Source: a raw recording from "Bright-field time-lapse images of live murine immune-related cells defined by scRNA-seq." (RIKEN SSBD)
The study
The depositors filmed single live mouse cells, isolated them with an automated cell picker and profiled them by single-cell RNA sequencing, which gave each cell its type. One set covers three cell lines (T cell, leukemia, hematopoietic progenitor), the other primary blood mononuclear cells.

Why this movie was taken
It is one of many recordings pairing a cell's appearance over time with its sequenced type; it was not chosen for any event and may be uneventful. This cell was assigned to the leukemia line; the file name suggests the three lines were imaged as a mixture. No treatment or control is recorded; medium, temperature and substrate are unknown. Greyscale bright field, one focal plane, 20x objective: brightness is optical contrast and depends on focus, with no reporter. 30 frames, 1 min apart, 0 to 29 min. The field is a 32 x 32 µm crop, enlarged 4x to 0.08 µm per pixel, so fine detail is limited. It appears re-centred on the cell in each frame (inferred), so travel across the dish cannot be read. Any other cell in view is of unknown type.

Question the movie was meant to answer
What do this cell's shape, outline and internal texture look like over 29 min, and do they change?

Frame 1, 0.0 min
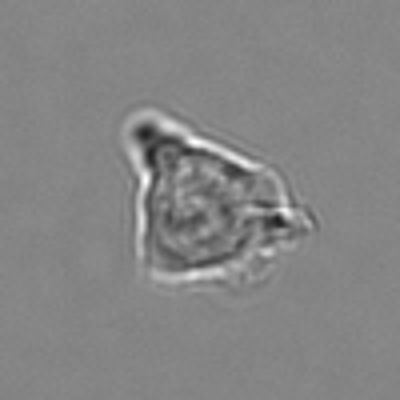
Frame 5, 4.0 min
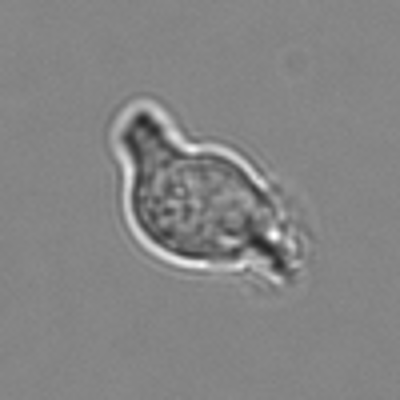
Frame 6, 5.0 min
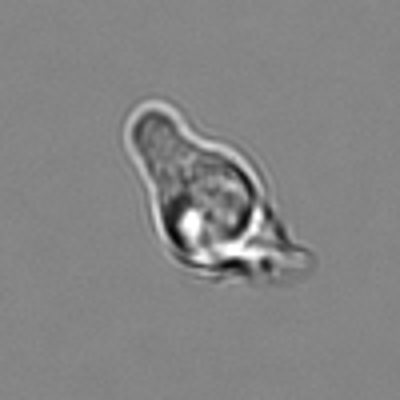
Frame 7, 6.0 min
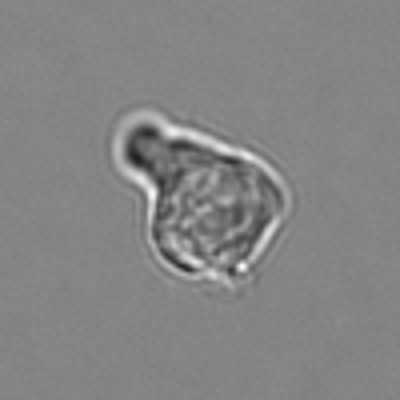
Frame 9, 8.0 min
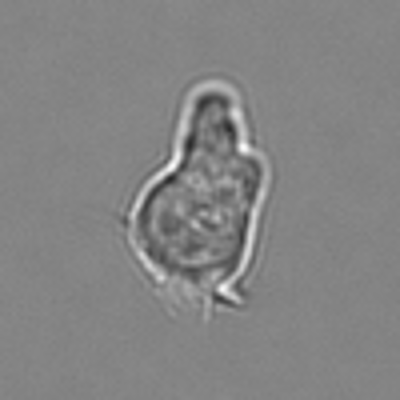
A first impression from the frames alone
The knob keeps returning to one absolute direction, as if the rear were anchored or cued. Seen: in all 30 frames a knob or cap can be found in roughly the same sector of the image. One-minute swings (1, 8, 16 and 29 min) are generally followed by a return towards the mean direction, except the last, where the movie ends. The front meanwhile folds, splits and shifts. Identity is uncertain at 10 to 12 min. Inference: a freely roaming amoeboid cell with fronts this unstable might be expected to turn more. The knob could therefore be a sticky foot holding the cell in place while the front makes repeated failed attempts to leave, and not a trailing uropod. A stable external cue (gradient, flow, neighbour outside the crop) or simple persistence would look similar. The crop removes translation but presumably not rotation.

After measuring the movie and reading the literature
Trailing knob stops and becomes an anchor
Camera background hidden in the cropped frames shows that this one leukemia cell travelled about 106 micrometres in 15 minutes with its knob mostly behind it, and that from 18 to 29 minutes the knob stayed put in the camera's view while the rest of the cell kept folding and swinging.

The first reader saw a knob that kept pointing to the upper left and asked whether it was a trailing rear or a foot. Two limits come first. Nothing in these crops tests contact with the dish, and the background used as reference probably belongs to the camera, so stage motion during the travelling phase cannot be excluded. And the early 'returns' of the knob are no better than a random walk (p 0.24).

What can be recovered is the crop's travel. A faint stationary background pattern gives a translation in 29 of 29 intervals, and one- and two-minute estimates agree to a pixel. No rotation is needed. No averaging enters: each interval is matched from two single frames. Re-centring by the depositors hid the travel; undoing it makes the late knob stiller, and leaving it in makes the knob scatter.

Up to 15 min the cell travels 106 um net, and the knob tip as far, mostly at the rear but up to 48 degrees off. Whether the knob follows each turn is undecided: that result vanishes if the other lobe is taken as the knob at 10 to 12 min. From 18 to 29 min the cell stops. The centroid still moves about 2 um per step, but the tip spreads only 0.46 um. Without hand marks, the cell edge is stillest on the knob side (0.23 um) and varies by 2 um on the opposite side. Uneven edge motion alone also occurs in control cells, but there the cell had not been travelling. So both readings hold in turn: moving rear, then fixed foot. This is one cell; none of the four other moving cells shows a fixed phase.

The constant direction may be shared. Five of five moving cells head 292 to 324 degrees, one of them round and without a knob; without this cell the test gives p 0.012 (n = 4), and p 0.046 with only the three I opened. Two cells show no net motion. In the progenitor cell the knob can lie 114 degrees off the rear while travel stays straight, so the knob does not simply point upstream. Flow, tilt, stage jolts and stage drift remain possible, and sessions are unknown.

Nearest in print is a drug-treated leukemic T cell whose stuck tail holds while the body moves on; rear-adhered lymphocytes facing downstream are also known. No source paper was found. What remains new is the timed sequence in one cell, and the caution that travel can be read from these crops. Uncropped frames would settle the dish frame; interference reflection would test the foot.

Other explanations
1. Anchored foot throughout (first reader): the tip moves 106 um by 15 min, so excluded early in the camera frame; supported for 18-29 min. Whole movie under 0.03, unless the stage carried the dish (rival 4).
2. Trailing uropod throughout: fits until about 16 min; fails late, when the tip is about threefold stiller than the centroid and the knob-side edge about eightfold stiller than the opposite edge. Under 0.05. Caveat: uneven edge motion alone is not special; two control cells have max/min ratios of 4.1 and 7.6, because any one-sided protrusion does this. The special part is that a cell that had been travelling has a still knob while its centroid moves.
3. Active migration followed by ordinary failure of rear detachment, no outside cue: fits the amoeboid shape, speed and stop; does not explain the common heading. About 0.3.
4. Stage or camera drift in the travelling phase: could give a common heading across cells. Against: uneven steps, a sudden stop, and two recordings with almost no net motion, which may be other sessions. The co-moving blob may be optical dust and does not decide. About 0.15-0.2.
5. Rotated crops: rejected. 
6. Recentring making a fixed tip: rejected; alignment reduces, and unaligned crops enlarge, the scatter of the knob.

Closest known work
Nearest: PMC2808253 (passages read). Human leukemic CCRF-CEM T cells given Y-27632: the uropod often became a long tail that stayed attached while the body with a ruffling front moved on, and usually retracted later. Same: stuck rear, active front. Differs: drug, ICAM-1, elongating tail. Left as new: only the timed sequence in one cell without recorded treatment, with a short knob and over 100 um of camera-frame travel before the stop.
PMC10651737 (review, passages read): under flow, lymphocytes are front-attached (upstream) or rear-adhered (downstream); HSB2 leukemic cells go downstream. Same geometry if there is flow here, which is unknown.
PMC8058417 (passages read): VLA-4 adhesiveness higher at the T cell rear, LFA-1 at the front. A candidate mechanism, untested here.
PMC11355451 (abstract only): stage offsets in multi-sample time-lapse; relevant to the drift rival.

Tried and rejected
Camera or dish origin of the pattern by sub-pixel registration: suggestive only, with unstable fits in other movies. Rolling of round cells from interior texture: uninformative. Knob-heading coupling: depends on which lobe is the knob at 10-12 min, so no longer used as evidence. In the progenitor cell knob and heading are not clearly coupled (p 0.74 and 0.06). Search for fixed feet in other movers: none. Heading test repeated with closure-checked steps, without main and without other7: weaker but same direction. Displacement tracking failed the closure or acceptance checks for 14 of 29 steps in plate4_65, 8 in plate5_84 and 6 in plate12_56, mainly where shifts are large or a neighbour fills the crop. Knob tips were marked by one observer, not blinded.

